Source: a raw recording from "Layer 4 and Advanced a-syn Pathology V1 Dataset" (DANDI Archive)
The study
Alpha-synuclein preformed fibrils, which seed Lewy-like aggregates, were injected into mouse primary visual cortex (V1), and neuronal calcium was imaged there in vivo: layer 4 in Scnn1a-Cre:GCaMP8s mice 3-6 months after injection, and Thy1-jRGECO1a mice at 11-13 months.

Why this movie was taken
It is one of many recordings collected to follow V1 activity at an advanced stage after injection. It is a spontaneous run, 12 months after injection, in live Thy1-jRGECO1a mouse 1229; the file does not say whether this mouse got fibrils or was a control. Two-photon imaging of jRGECO1a, a red calcium indicator in excitatory neurons (brighter when they fire; it does not label aggregates). Left: fluorescence, fixed contrast. Right: dF/F in the same field against each pixel's 30th percentile, black 0% to white +32%; fine speckle is noise, embossed edges are tissue motion. The clip covers 59.6 s in 150 frames, 0.4 s apart, each averaging 4 raw frames taken at 10 Hz (raw 1817-2416 of 3005). Frames were rigidly aligned and smoothed in time and space, so brief or faint events are blurred. Scale not recorded; bleaching not corrected; the view may be rotated or mirrored. The excerpt was not chosen for its content and may be uneventful.

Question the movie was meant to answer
What spontaneous calcium activity, if any, occurs in this V1 field, where, when and how strongly?

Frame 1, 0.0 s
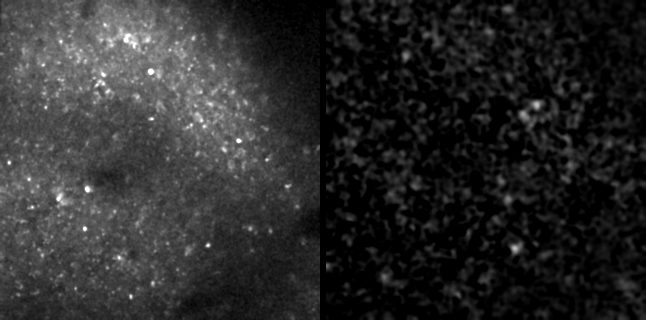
The excitatory neurons of this V1 field are mostly quiet as the run opens, with only a few small sites holding raised calcium. When such a neuron fires, voltage-gated channels let calcium into its soma and processes. jRGECO1a binds that calcium and brightens, then dims as pumps and buffers clear it; in other work on Thy1-jRGECO1a lines the signal halves within about 0.2 s of the last visual response [PMC6181368], so a signal lasting seconds implies continued spiking. Without a visual stimulus, V1 firing reflects recurrent cortical input, thalamic drive and arousal. The wider study asks whether seeded alpha-synuclein pathology alters that activity, but this mouse's treatment is not stated and aggregates are unlabelled.

Resting fluorescence comes mainly from textured neuropil, brightest in a band beside a dark corner, with few clearly outlined somata. The darker central patch may lie beneath a vessel or contain less indicator. The compact, very bright puncta show little dF/F now, so brightness alone does not mean firing; in other work, jRGECO1a accumulates in lysosomes [PMC4846379], and aged tissue carries autofluorescent lipofuscin, either of which could contribute.

In dF/F, two adjacent spots within the bright band and one near a faint, soma-sized body in the dimmer tissue stand modestly above the speckle. They are probably local calcium signals in cells or processes, but one frame cannot show their onset or exclude noise.

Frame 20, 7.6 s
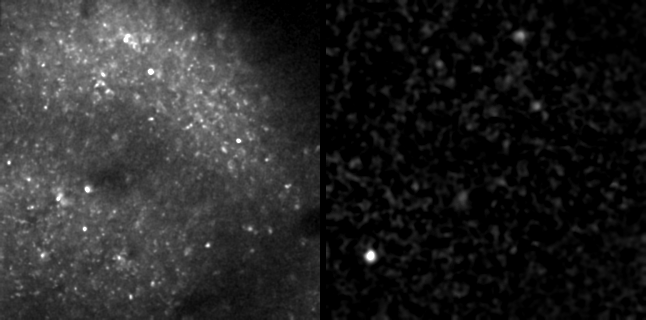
Calcium activity stays sparse and local, but one site in the dimmer tissue, near the edge of the field, becomes clearly active. It is flat at 0.0 s, raised by 0.8 s and strong by 2.4-3.6 s, sags around 4.4 and 6.4 s, and peaks at 7.2-7.6 s at about 50% over its baseline, when its small spot also stands out in raw fluorescence. A single jRGECO1a transient would have faded far sooner, so this neuron or process is probably firing repeatedly. Focus drift seems less likely because nearby bright puncta do not brighten with it.

A close neighbour switches on about 2 s later, is as strong as the first site at 3.2-4.0 s, stays active to 6.0 s and is gone by 6.8 s. Both dip around 4.4-4.8 s and recover by 5.6 s, which suggests partly shared input; the neighbour then falls silent while the first site climbs, so their firing also diverges. In the bright band one of the original pair is active until about 2.4 s, followed by a weaker spot just beside it around 4.0 s. These staggered timings argue against one synchronous network event. The site near the faint soma-sized body fades and returns around 3.6-4.0 s, which strengthens the case that its first signal was real. A common parent cell for the adjacent sites remains possible, since the connecting processes are not resolved.

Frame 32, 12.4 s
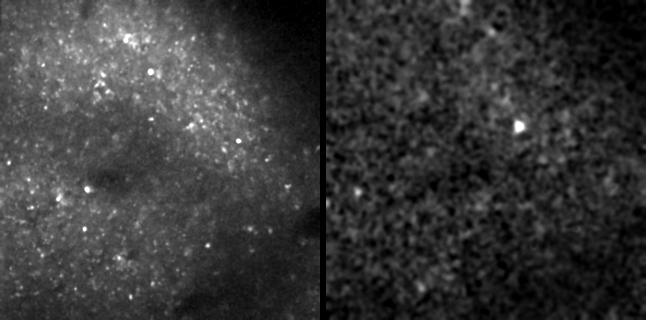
Activity moves between local sites as the neuron or process near the field edge falls quiet. Its jRGECO1a signal stays high to 9.2 s, falls by 9.6 s and is almost gone by 10.4 s. That decline is slower than the indicator's own decay, so firing probably tapers before calcium is pumped out and buffered. Its close neighbour rises again weakly at 8.4 s while this site is still active, so some shared input or a common parent cell remains plausible.

Other sites flare briefly: one in the bright band at 8.4-8.8 s, with a weaker spot beside it, and one in the dimmer tissue at 10.4-11.2 s. At 12.4 s a new bright-band site jumps from near baseline within 0.8 s to almost 50% above it and also brightens in raw fluorescence, suggesting a burst of spikes in a small cell part or process.

A weak, diffuse rise of about 5% accompanies it across much of the field. The bright, calcium-insensitive puncta neither blur nor brighten in proportion, as they would with a focus or illumination change, so this is probably calcium in the neuropil, the mesh of axons and dendrites, driven by shared input. In other work, spontaneous neuropil signals in mouse V1 are coherent over at least 200 micrometres [PMC5519560].

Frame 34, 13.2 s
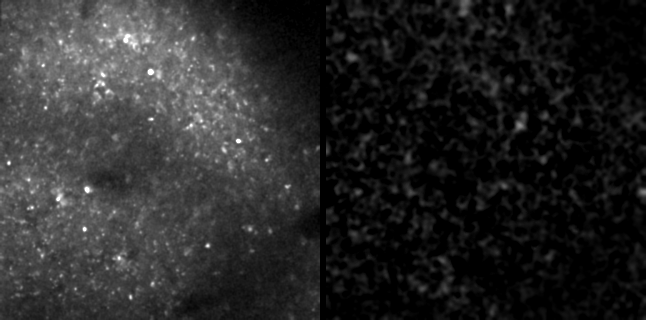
The bright-band site stops firing or fires much less, and its calcium falls quickly. Its jRGECO1a signal is strong at 12.4 s, smaller at 12.8 s and only a weak remnant at 13.2 s, while its spot in raw fluorescence also dims. This fits a brief burst followed by calcium buffering and extrusion, unlike the earlier site that stayed active for seconds. Smoothing blurs the true decay rate.

The diffuse dF/F rise also collapses, mostly between 12.8 and 13.2 s, and dips below its usual level by 13.6 s. The bright puncta keep their contrast and sharpness throughout, so shared neuropil input ending is the better explanation than a focus or brightness shift. Losing that background also removes a few per cent from each local site, which slightly exaggerates the fading of weak ones.

One small spot at the field margin, on the side of the dark corner, largely holds through this fall. It may be a separate local calcium rise, although alignment error at the edge remains possible.

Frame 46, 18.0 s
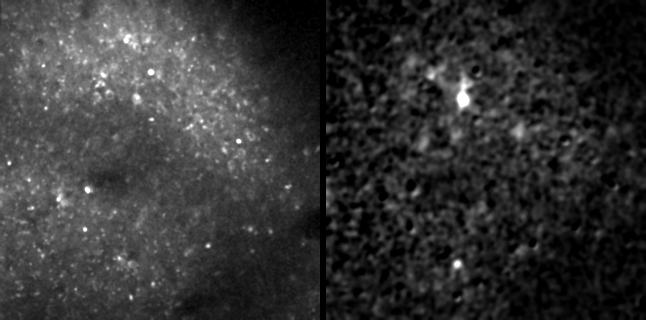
A neuron at the inner edge of the bright band probably fires a strong burst, giving the largest calcium rise among the frames described so far, about 60% over its baseline. It shows no dF/F signal at 17.2 s, is clearly raised at 17.6 s, and by 18.0 s a compact, soma-sized body stands out even in raw fluorescence. A weaker streak joins it on the band side, perhaps a proximal dendrite or an overlapping neighbour.

Smaller signals precede it. A short row of bright-band spots lights together at 14.8 s and partly persists at 15.6 s, as might occur along one active process or among neighbours sharing input. A site in the dimmer tissue is active at 15.6 s and again at 18.0 s, so it probably fires repeatedly.

The diffuse signal of almost the whole field sinks about 6% at 17.2 s, then rebounds. The bright puncta keep their contrast through the dip, so it is probably a lull in shared neuropil activity followed by its return, with the neuron's burst riding on the upswing. Dark rims at puncta at 18.0 s mark a slight sideways tissue movement, too small to create a new body.

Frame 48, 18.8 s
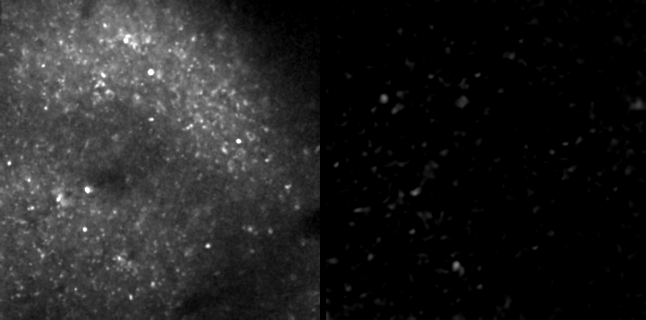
The neuron at the inner edge of the bright band probably stops its burst, and its calcium is buffered and pumped out. Its jRGECO1a signal is still strong but smaller at 18.4 s; by 18.8 s only a weak remnant is left and the soma-sized body hardly stands out in raw fluorescence. The adjoining streak fades alongside it, consistent with a dendrite of the same cell, though a neighbour sharing its input would look similar.

The repeatedly active site in the dimmer tissue holds at 18.4 s, then fades to a remnant. Both losses coincide with a sharp drop in the diffuse signal across almost the whole field, from a few per cent above its usual level to about 5% below it. Bright puncta keep their contrast and stay sharp, so this is probably shared neuropil activity switching off rather than a focus or brightness shift. The neuron falls much further than its surroundings, which favours real calcium decay in the cell itself.

At the field margin beside the dark corner a small spot appears at 18.4 s and lingers to 18.8 s. It could be a new local calcium rise, but it is weak and follows the slight tissue movement.

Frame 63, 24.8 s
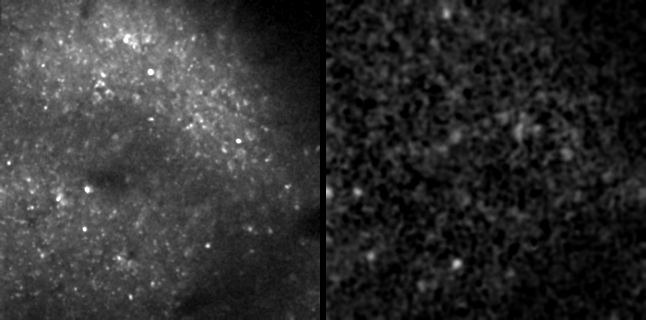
The network falls into its deepest lull so far, then small clusters of neurons or processes fire again. At 19.2-19.6 s hardly any site is active and the diffuse signal lies about 9% below its usual level, while the bright puncta keep their contrast; shared neuropil activity has probably paused. In the bright band, two touching spots flare together at 21.6 s, after only a faint hint at one of them at 20.8 s, and have largely faded by 22.8 s. The same patch is raised again at 24.8 s, more weakly and with a different balance between spots. This suggests neighbouring cells or processes with partly shared input, though branches of one neuron are possible.

The repeatedly active site in the dimmer tissue lingers as a trace at 20.0 s, rises only weakly at 22.8 s, is lost by 24.0 s and is strong at 24.8 s. A separate site near it is brighter at 22.0-22.4 s. Several other scattered spots join at 24.8 s.

A broad dF/F rise accompanies both the 21.6 s and 24.8 s events and probably reflects neuropil activity returning. The raw texture softens slightly at 24.4-24.8 s, so a small tissue movement may blur the weaker spots then.

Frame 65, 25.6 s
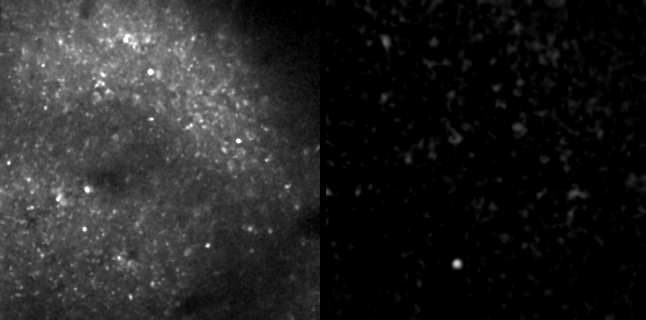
One neuron or process in the dimmer tissue, probably the repeatedly active site, keeps its calcium high while the rest of the field falls back. Its jRGECO1a signal strengthens from 24.8 to 25.2 s, to nearly 40% over baseline, and still holds most of that at 25.6 s, so spiking probably continued beyond the onset. Because it stays up while its surroundings drop below baseline, this is stronger evidence for local firing than its earlier appearances.

The sites active with it at 24.8 s do not last. A bright-band site and another at the band's inner edge hold or rise slightly at 25.2 s, then leave weak remnants at 25.6 s, while those nearer the field edge fade. Calcium clearance would do this. The broad dF/F rise recedes at 25.2 s and collapses by 25.6 s, and because bright puncta do not fade in step this is probably the shared neuropil signal ending. Part of the weaker sites' loss is that background leaving them, so the shared activity at 24.8 s probably lay more in the neuropil than in many separately firing cells.

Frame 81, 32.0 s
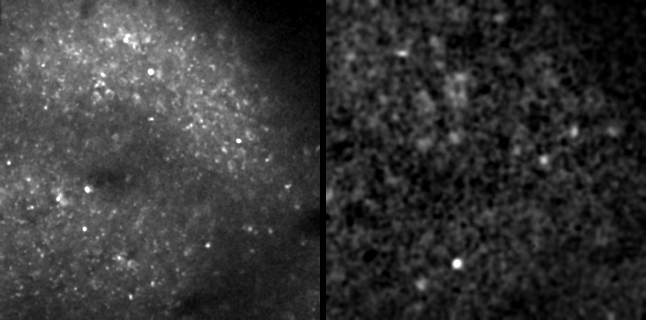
The repeatedly active neuron or process in the dimmer tissue stops and starts again, strengthening the case for intermittent bursts. Its jRGECO1a signal is lost by 26.4-26.8 s, returns weakly at 27.6 s, is absent at 28.8 s, hovers near the noise around 30.0-30.8 s and becomes the strongest site at 32.0 s.

Other neurons or processes fire in turn. Separate bright-band sites rise at 27.6 s, when a small cluster nearer the field edge also flares. At 30.0 s a compact band spot, a nearby touching pair and a site at the band's lower flank are active together, then fade to traces or nothing by 30.8 s. Shared input could group them, but different sites dominate at 32.0 s, so no single ensemble clearly repeats.

The bright band also shows a weak, soma-sized patch at 32.0 s, where the inner-edge neuron burst at 18.0 s. The diffuse signal, about 7% below its usual level at 26.4 s, climbs well above it by 32.0 s. The raw texture is still sharp then and the puncta do not brighten in step, so shared neuropil activity probably rises across the field and adds a few per cent to the weaker signals.

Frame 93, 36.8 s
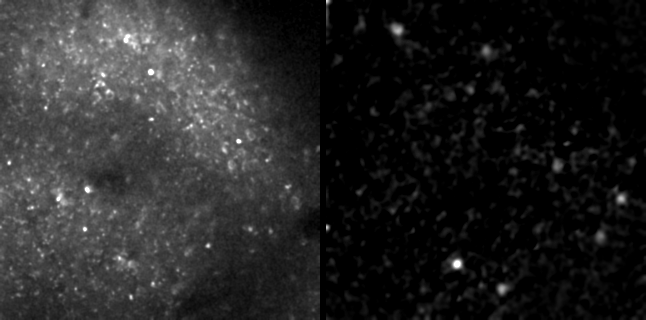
Several bright-band neurons or processes fire one after another, in one of the busier stretches so far. The soma-sized patch from 32.0 s resolves by 32.8-33.6 s into a compact body with an extension on the band side. Position and extension match the inner-edge neuron that burst at 18.0 s, which favours a cell body with a proximal dendrite firing again. A touching pair lights at 32.8 s, but only one member stays strong at 33.6 s, so the two are at least partly independent. Different sites lead at 34.0-34.4 s and, on the band's lower flank, at 36.0 s. Their order suggests loosely shared drive rather than a smooth wave.

The repeatedly active site stays high from 32.0 to 34.4 s, weakens to a trace at 35.2 s, returns by 36.0 s and is strong at 36.8 s: another pause between bursts.

The tissue moves throughout this stretch, with puncta blurring from about 32.4 s and worst at 34.0-34.4 s, so weak or stretched spots are uncertain. The neuropil signal is also at its highest so far. Movement with raised activity would fit an aroused or running animal, but neither was measured. By 36.8 s the field is sharp again and the diffuse signal has collapsed, deepening the fading at the 36.0 s site, yet a few scattered sites stand out, supporting local calcium rises.

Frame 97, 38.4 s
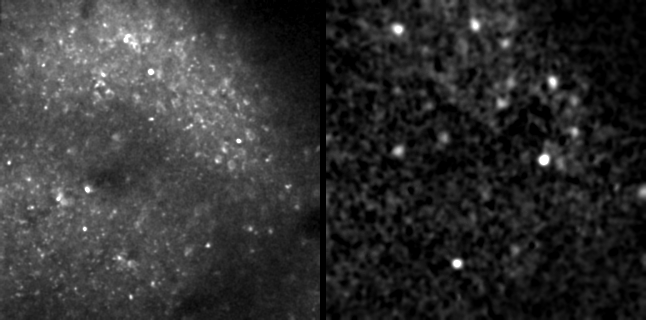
Bright-band neurons or processes are recruited in a staggered burst while the repeatedly active site in the dimmer tissue keeps firing. The strongest newcomer, on the band's lower flank, appears at 37.2 s as its close neighbour weakens. Its calcium climbs from about 30% to 70% above baseline by 38.4 s, when it also stands out in raw fluorescence, suggesting continued spiking; in dF/F this later climb is hidden by the display ceiling. The neighbour returns only weakly, so the two are at least partly independent.

Other band sites join at 37.6 and 38.0 s, and one toward the outer flank climbs steadily to 38.4 s. A site at the band's broad end, near the field edge, is already strong by 37.2 s. Overlapping but unequal onsets fit partly shared cortical drive or arousal, which was not measured.

Meanwhile three sites in the dimmer tissue and near the field edge lose their calcium signal despite a broad dF/F rise from 37.6 s, so fading background cannot explain their decay. That rise is probably shared neuropil activity, because the bright puncta stay sharp and do not brighten with it, and it may add a few per cent to the weaker newcomers.

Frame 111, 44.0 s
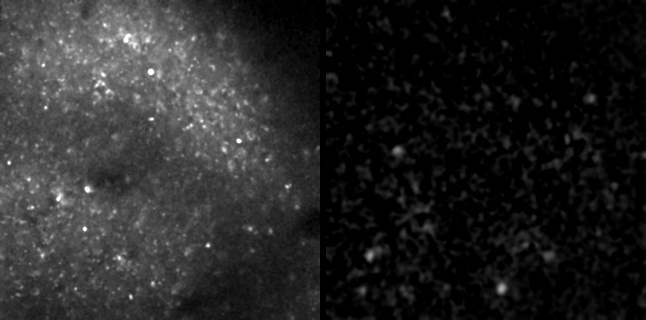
A pair of bright-band neurons probably fires a strong burst together, after which the whole field falls to a near lull. The two touching bodies are absent in dF/F at 40.4 s, rise together at 40.8 s and by 41.2 s are 55-70% above baseline, standing out in raw fluorescence. By 42.0 s one is almost gone, while the other leaves a remnant still present at 43.2 s. Each position has been active without the other before, one at 1.6 s and one at 12.4 s, so two sources sharing input are likelier than one cell. Two nearby sites lead at 39.2 and 40.4 s, suggesting loosely shared local drive.

The strong lower-flank site peaks at 38.8 s and has largely stopped by 40.4 s, while a close neighbour is active at 42.0-43.2 s, supporting their independence. The dimmer-tissue site strong at 38.4 s fades gradually, is weak by 41.2 s and is gone by 42.0 s. Another there, active from 38.0 s, peaks around 40.4 s, disappears, and returns weakly at 44.0 s.

The diffuse signal collapses after 41.2 s and again by 44.0 s without loss of sharpness or contrast in the bright puncta. The lull is therefore probably real, in neuropil as well as at local sites.

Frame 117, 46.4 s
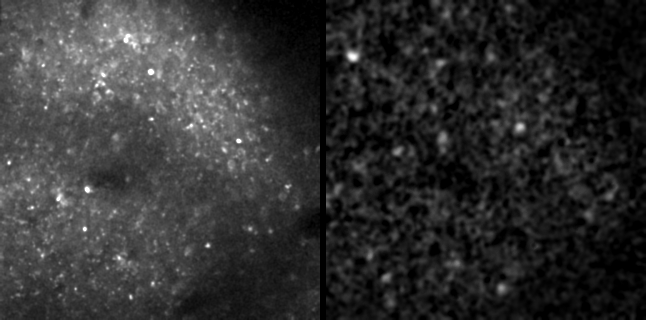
Local firing resumes across the field, one neuron or process after another. At the bright band's inner edge one site rises at 44.4 s, peaks at 44.8 s and is nearly gone by 45.6 s. Another band site is strong at 45.2-45.6 s and lost by 46.4 s, so both fit brief bursts followed by calcium clearance. A third, at the band end near the field edge, instead builds from 45.2 s to become the strongest signal at 46.4 s, suggesting sustained or accelerating spiking. A fourth, where one of the 41.2 s pair lay, jumps from near baseline between 46.0 and 46.4 s while its partner stays weak.

In the darker central tissue, an elongated signal emerging at 46.0-46.4 s coincides with another faint soma-sized body, distinct from the one noted in the dimmer tissue at the start, which favours firing by that cell. A nearby site, active at 44.0-44.4 s, returns with it, so shared input is possible.

The repeatedly active neuron or process in the dimmer tissue stays silent until 46.0 s and only begins to rise at 46.4 s. A different dimmer-tissue site, nearer the field edge, peaks at 44.4 s, dips and returns by 46.4 s. The diffuse signal also recovers, consistent with shared neuropil activity returning as local firing picks up.

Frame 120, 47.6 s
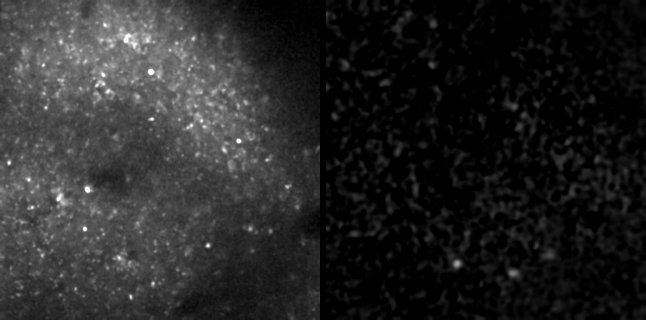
A bright-band neuron or process and the repeatedly active site in the dimmer tissue fire briefly together, then the band falls almost silent. The band site that jumped at 46.4 s peaks at 46.8 s and stays strong at 47.2 s, but only a trace is left at 47.6 s. The dimmer-tissue site surges at 46.8 s from a faint signal, holds at 47.2 s and remains visible at 47.6 s. Their overlapping peaks could reflect shared input, though one coincidence cannot show it.

Other cells quiet earlier: the band-end site weakens by 47.2 s, while the faint soma-sized body in the darker central tissue fades over 46.8-47.2 s and also dims in raw fluorescence, consistent with calcium clearance after firing.

The band site's final drop within 0.4 s is fast but plausible, since jRGECO1a in Thy1 lines halves in about 0.1-0.2 s after a visual response [PMC6181368]. The diffuse signal collapses field-wide with it while bright puncta keep their contrast, so shared neuropil activity probably ends at the same time. Against that fall, a separate dimmer-tissue site, faint at 47.2 s, strengthens and a weaker neighbour appears, favouring new local calcium rises.

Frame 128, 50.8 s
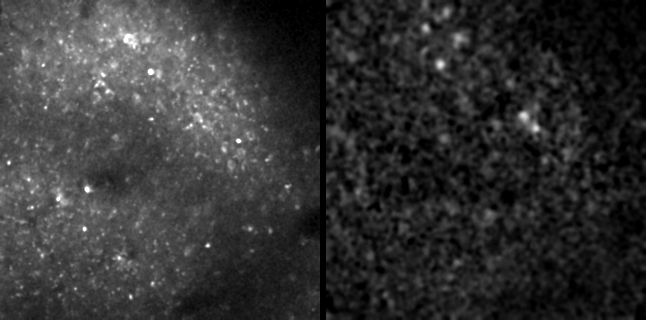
A bright-band neuron, at the position of the other member of the 41.2 s pair, fires a strong, probably sustained burst, then slows. Absent in dF/F at 48.0 s, it is strong by 48.8 s and reaches the display ceiling at 49.2-49.6 s, when its compact body rises about 60% above baseline and brightens in raw fluorescence. Its former partner stays silent, which supports two separate sources. It peaks while the background is low and is weaker at 50.4-50.8 s while the background rises, so background drift cannot explain either phase. A touching spot on its other side strengthens only at 50.8 s, favouring a third source.

Toward the band's broad end, two close neighbours fire in succession: one is active at 48.8-49.6 s and fades through 50.0-50.4 s, as the other climbs from 50.0 s to a peak at 50.4 s. This handover suggests separate cells or processes rather than one continuous burst. The faint soma-sized body in the darker central tissue rises weakly by 50.4 s.

Elsewhere, the lower-flank signal and a brief flare near the field edge decay by 49.6 s, while paired dimmer-tissue sites persist until then. New sites at the band's broad end at 50.8 s are less certain, because shared neuropil signal rises field-wide.

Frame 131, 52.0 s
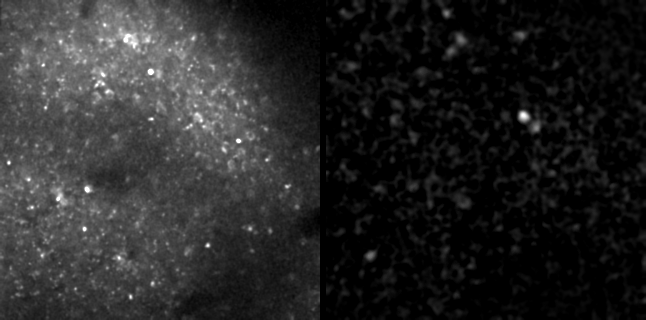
A bright-band neuron or process, probably the one that burst at 49.2-49.6 s, fires again. Its jRGECO1a signal dips at 51.2 s, recovers by 51.6 s and is strongest at 52.0 s, while its touching partner weakens from 50.8 to 51.6 s and only partly recovers. The opposite trends favour two sources, and a rise against a falling background argues for renewed spiking.

Toward the band's broad end, two sites doubted at 50.8 s strengthen at 51.2 s and stay high at 51.6 s as the background drops, which supports local firing. Both then fade by 52.0 s, while a weaker spot beside one lingers, perhaps a process or neighbour. Another strong site there falls to a remnant between 50.8 and 51.2 s, as expected if its burst stops, since the indicator clears quickly in these lines and the tissue stays sharp.

The dimmer-tissue site near the field edge, where firing lasted for seconds early in the run, strengthens at 51.2 s and persists weakly, and a faint new band site appears at 52.0 s. The field-wide fall again leaves the bright puncta unchanged, so it is probably shared neuropil activity subsiding, and it takes only a few per cent from each site.

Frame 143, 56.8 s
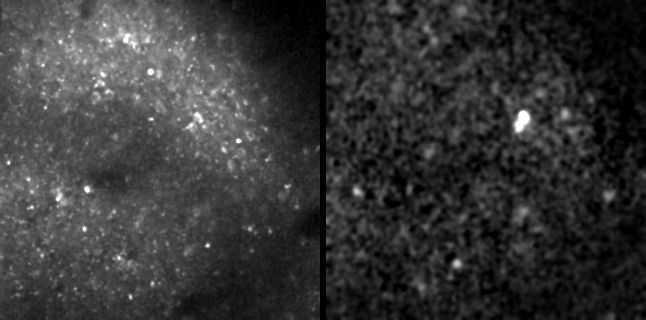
Two touching bright-band neurons, one probably the 49.2-49.6 s burster, fire the strongest burst of this stretch after a near-silent pause in the band. The burster's jRGECO1a signal weakens by 52.8 s, when its touching partner is about as strong, and both are gone by 53.6 s. It returns at 56.4 s, and at 56.8 s it reaches the display ceiling and brightens in raw fluorescence. It now fires with the spot on its other side, the same pairing as at 41.2 s. Because that spot also burst without it, at 12.4 and 46.8 s, the two are probably neighbours sharing input rather than a soma and its process. The earlier partner stays quiet, further supporting separate sources.

During the pause, the dimmer-tissue site near the field edge, active since 51.2 s, peaks at 53.6 s and is lost by 55.2 s. A row of spots along the band lights at 54.4 s, one already weakly active from 52.8 s; they may be one process or neighbours sharing input.

The diffuse signal sinks by 56.0 s and rebounds at 56.8 s with the burst. Bright puncta stay sharp and do not brighten in proportion, so shared neuropil drive probably rises then; the pair far exceeds its surroundings.

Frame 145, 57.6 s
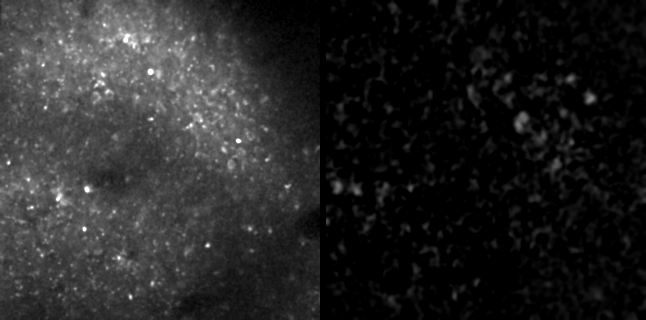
The bright-band neuron that burst at 56.8 s probably stops firing, and its calcium is buffered and pumped out. Its jRGECO1a signal and that of its touching spot stay very high at 57.2 s, with the neuron's own spot slightly smaller. By 57.6 s both are weak remnants, and the body no longer stands out in raw fluorescence. Their near-parallel loss, after separate bursts earlier in the run, fits neighbours whose shared input ends. Most of the fall takes 0.4 s, which the fast decay of jRGECO1a in these lines allows. The diffuse signal collapses across the field with it while the bright puncta keep their contrast, so shared neuropil activity probably ends at the same moment.

Some fading starts earlier: one dimmer-tissue site and another near the field edge weaken by 57.2 s, before the sharp collapse. Against it, a site on the band's outer flank strengthens at 57.2 s and persists, and a spot beside the still-active dimmer-tissue site near the field edge emerges at 57.6 s. Both are probably local calcium rises, though alignment error could contribute to the edge spot.

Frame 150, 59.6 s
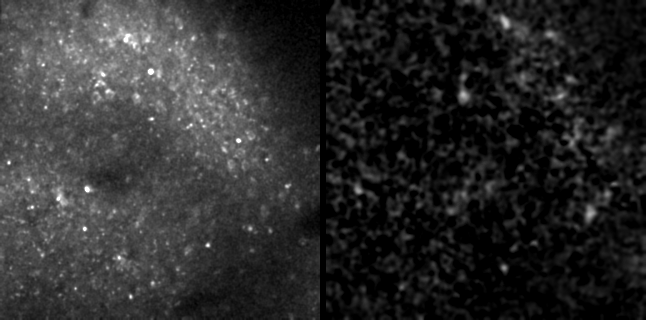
A neuron at the inner edge of the bright band, at the position that burst at 18.0 and 32.8-33.6 s, fires a strong, brief burst, then probably stops. Its jRGECO1a signal begins at 58.4 s, while the background is still low, and reaches the display ceiling at 58.8-59.2 s, when a compact soma-sized body rises nearly 50% and brightens in raw fluorescence. Thin extensions on opposite sides suggest proximal dendrites; the one on the band side also appeared in the earlier bursts. About a third of the signal is left at 59.6 s, far too large a drop to come from the slight fall in background.

On the band's lower flank, another neuron or process survives the field-wide low at 58.0 s, climbs to a peak at 58.8 s and is largely lost by 59.6 s. Its earlier onset and decay point to separate firing. An arc-like signal at 58.0-58.8 s curves around the brightest persistent punctum, so its dark centre is that unresponsive deposit rather than a nucleus. It may be active cytoplasm around the deposit, or a neighbour and an edge effect.

The 56.8 s burster is silent by 58.0 s. Late sites beside the dark corner and near the opposite field edge keep local activity sparse and staggered to the end, while the diffuse neuropil signal falls and recovers across the whole field.

